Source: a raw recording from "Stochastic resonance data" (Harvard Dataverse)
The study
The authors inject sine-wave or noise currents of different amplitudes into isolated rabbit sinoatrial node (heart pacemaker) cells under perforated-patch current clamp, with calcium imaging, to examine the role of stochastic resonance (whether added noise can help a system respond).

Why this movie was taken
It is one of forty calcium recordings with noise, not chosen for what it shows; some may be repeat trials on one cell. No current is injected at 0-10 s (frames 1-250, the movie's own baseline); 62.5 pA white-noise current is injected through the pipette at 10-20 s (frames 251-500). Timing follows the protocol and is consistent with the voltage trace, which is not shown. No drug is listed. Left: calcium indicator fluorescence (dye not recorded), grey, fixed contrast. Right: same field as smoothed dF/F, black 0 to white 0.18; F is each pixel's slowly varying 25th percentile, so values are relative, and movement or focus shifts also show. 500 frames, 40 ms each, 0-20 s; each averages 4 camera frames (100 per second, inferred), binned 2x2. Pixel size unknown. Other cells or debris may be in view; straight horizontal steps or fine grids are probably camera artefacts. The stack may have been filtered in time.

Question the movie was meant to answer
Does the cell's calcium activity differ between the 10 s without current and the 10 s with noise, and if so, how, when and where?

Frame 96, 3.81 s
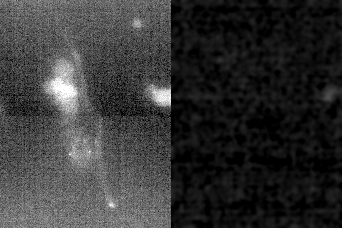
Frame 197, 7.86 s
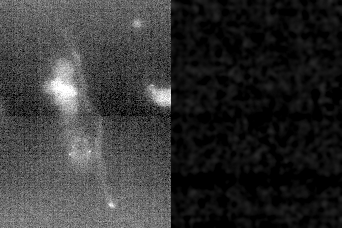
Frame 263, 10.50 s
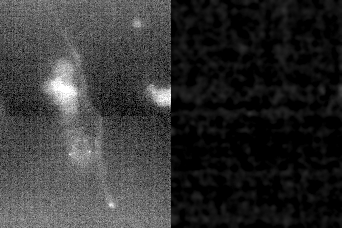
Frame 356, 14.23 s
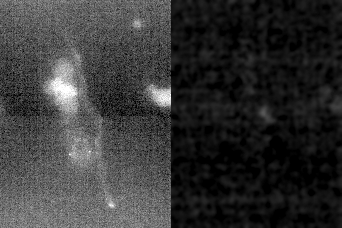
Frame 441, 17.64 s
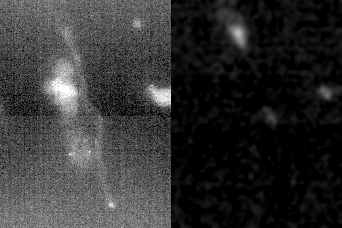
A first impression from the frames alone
Premature local release is followed by a pause without current, but by an on-time beat during noise. Seen in frames and notes: four local releases come unusually early, about 0.44, 0.36, 0.48 and 0.40 s after the preceding beat's peak (4.65, 8.50, 12.34, 15.83 s). The two without current precede the two pauses (next full beat 1.7 and 2.8 s after the previous one). The two in noise are followed by beats at 12.63 and 16.19 s, about 0.76 s after the previous beat, which is the normal interval. The kymograph shows the pairs as double bands near 12.4 and 16 s, and as a partial band alone near 4.9 and 8.5 s. So an early wave in noise neither resets nor hastens the next beat. Inference: early waves may spend part of the store before the membrane is ready, so that no late-diastolic release remains to reach threshold. In noise, either a second site (the upper end at 15.99 s) or the injected current may supply the missing depolarization. This is more specific than 'local releases fail without noise', but rests on two events per condition.

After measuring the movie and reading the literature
Early calcium releases often fail to start heartbeats
In one rabbit heart pacemaker cell, 5 of 7 local calcium releases that began within 0.6 s of a beat failed to start the next beat when no current was injected, while 0 of 9 later ones failed; all 6 early ones in strong electrical noise were followed by a beat, but whether the noise was the cause is untested.

Three tests that the noise claim needs could not be run: voltage at each release, a second cell, and a return to zero current. Within recording 599 alone the noise effect is not significant (2 of 4 early releases failed without current, 0 of 6 in noise, p=0.13).

A sinoatrial cell normally starts each beat with a local calcium release. In 599 this is easily seen: calcium usually rises first near the bend, then everywhere within about 0.1 s. The first reader saw that releases coming too soon were followed by pauses without current and by on-time beats in noise.

The pauses are real. Releases at 0.48 and 0.44 s after the last beat's onset were followed by intervals of 1.64 and 2.84 s, against 0.68-0.88 s otherwise. In 62.5 pA noise, releases at 0.44 s (15.80 s) and 0.48 s (18.16 s, missed by the reader) were followed by beats at 0.72 and 0.64 s. The reader's 12.32 s example began at 0.56 s and ran straight into its beat. Earlier noise releases went with shorter intervals, so 'does not hasten' fails.

Recording 593 is the same cell. Together, without current, 5 of 7 releases at or before 0.60 s failed and 0 of 9 later ones. Failed releases came earlier at every threshold tried (permutation within recordings p 0.001-0.008). In 62.5 pA noise 0 of 6 early releases failed, but at 12.5 pA 1 of 1 did. Adding 593 makes the noise contrast p 0.015-0.076, so it leans on another, slower recording. Isolated releases in 593 much later than 0.6 s also fail: timing is one factor.

The releases are not made by display: the grey panel shows them at 30-57 SD. Averaging to 40 ms could move an event across the cut; with one-frame jitter the split held in 77% of trials. Possible time filtering and the cropped excerpt of one focal plane could hide small releases elsewhere.

Mechanism is untested. Store exhaustion fits less well, because a normal-time bend release followed the early one and still failed, though releases do shrink in pauses. Marginal ignition fits better; a faint distal rise supports it in 599 (3 of 3) but is clear in only 1 of 11 failures in 593.

Nearest known is failed ignition after weak release in guinea-pig cells (PMC8063038); release timing predicts cycle length in rabbit (PMC3695077). The source paper says noise removes pauses. What remains new is the timing split, in one cell.

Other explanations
1. Slow change of cell state, or chance, explains the noise difference: about 0.4, equal to the noise explanation. For: one cell; 3 of the 5 failures come from 593, a slower recording; no return to zero current; p=0.13 within 599. Against: rescanned permutation p 0.005-0.025, though intervals are not independent.
2. Noise current drives beats directly, whatever the releases do: about 0.2 for the noise part. For: injected at the membrane. Against: releases precede the noise beats and follow their timing (partly built in). Needs voltage.
3. Store spent early, so no late release remains (reader's inference): about 0.15 for the failures. For: bend releases shrink within pauses (599 0.101, 0.064; 593 0.091, 0.068, 0.022), and none is seen in 599 from 9.4 to 10.8 s. Against: after the early upper release the bend released at a normal time and failed; in 593 releases continued every 0.76-0.88 s through a pause.
4. Failure set by size or reach of the release rather than by timing: about 0.25 for the failures, not separated here. For: published failed ignition follows weak release (PMC8063038). Against: some failed releases were large (0.093, 0.101); a size-matched test was not made.
5. A second active site sums to threshold in noise: about 0.15, compatible with the best explanation. For: the upper end fires before several noise beats. Against: not needed at 12.32 s; upper plus bend without current failed.
6. Movement, focus, display: below 0.03.
Rivals 1, 2 and 5 concern the noise part, 3 and 4 the failures; they overlap.

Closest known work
Nearest: PMC8063038 (opened, passages): guinea-pig dormant cells under cAMP; missed action potentials ('failed ignition') follow failed escalation of the local-release ensemble. Same kind of event, with voltage; differs in species, drug, and weakness rather than earliness as predictor.
PMC13174630 (opened, parts): same data set; noise removes pauses and amplifies release-voltage coupling; no sorting by release time in the parts read.
PMC3695077 (opened, passages): rabbit cells; release period predicts cycle length and early coordinated release makes SHORT cycles. The noise window agrees; the early failures without current are the opposite outcome.
PMC4337365 (opened, passages): review linking release-timing variability to irregular beating; no early-failure rule seen.
PMC3923067 (abstract opening only): cycle-length restitution model, not tested.
Left as new: the timing split (5 of 7 against 0 of 9) in one cell, and the unproven idea that strong noise removes it.

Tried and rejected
Store exhaustion as the sole cause of the first missed beat (later releases at another site and continued cycling argue against it). 'Early releases in noise never hasten the beat' (the shortest noise interval followed one). 12.32 s as clearly premature. Earliness as the only reason for failure (late releases in 593 also fail). The distal rise as general evidence (clear in only 1 of 11 failures in 593). 588, 592, 601, 608 as replicates. A significant noise effect within 599 alone (p=0.13).

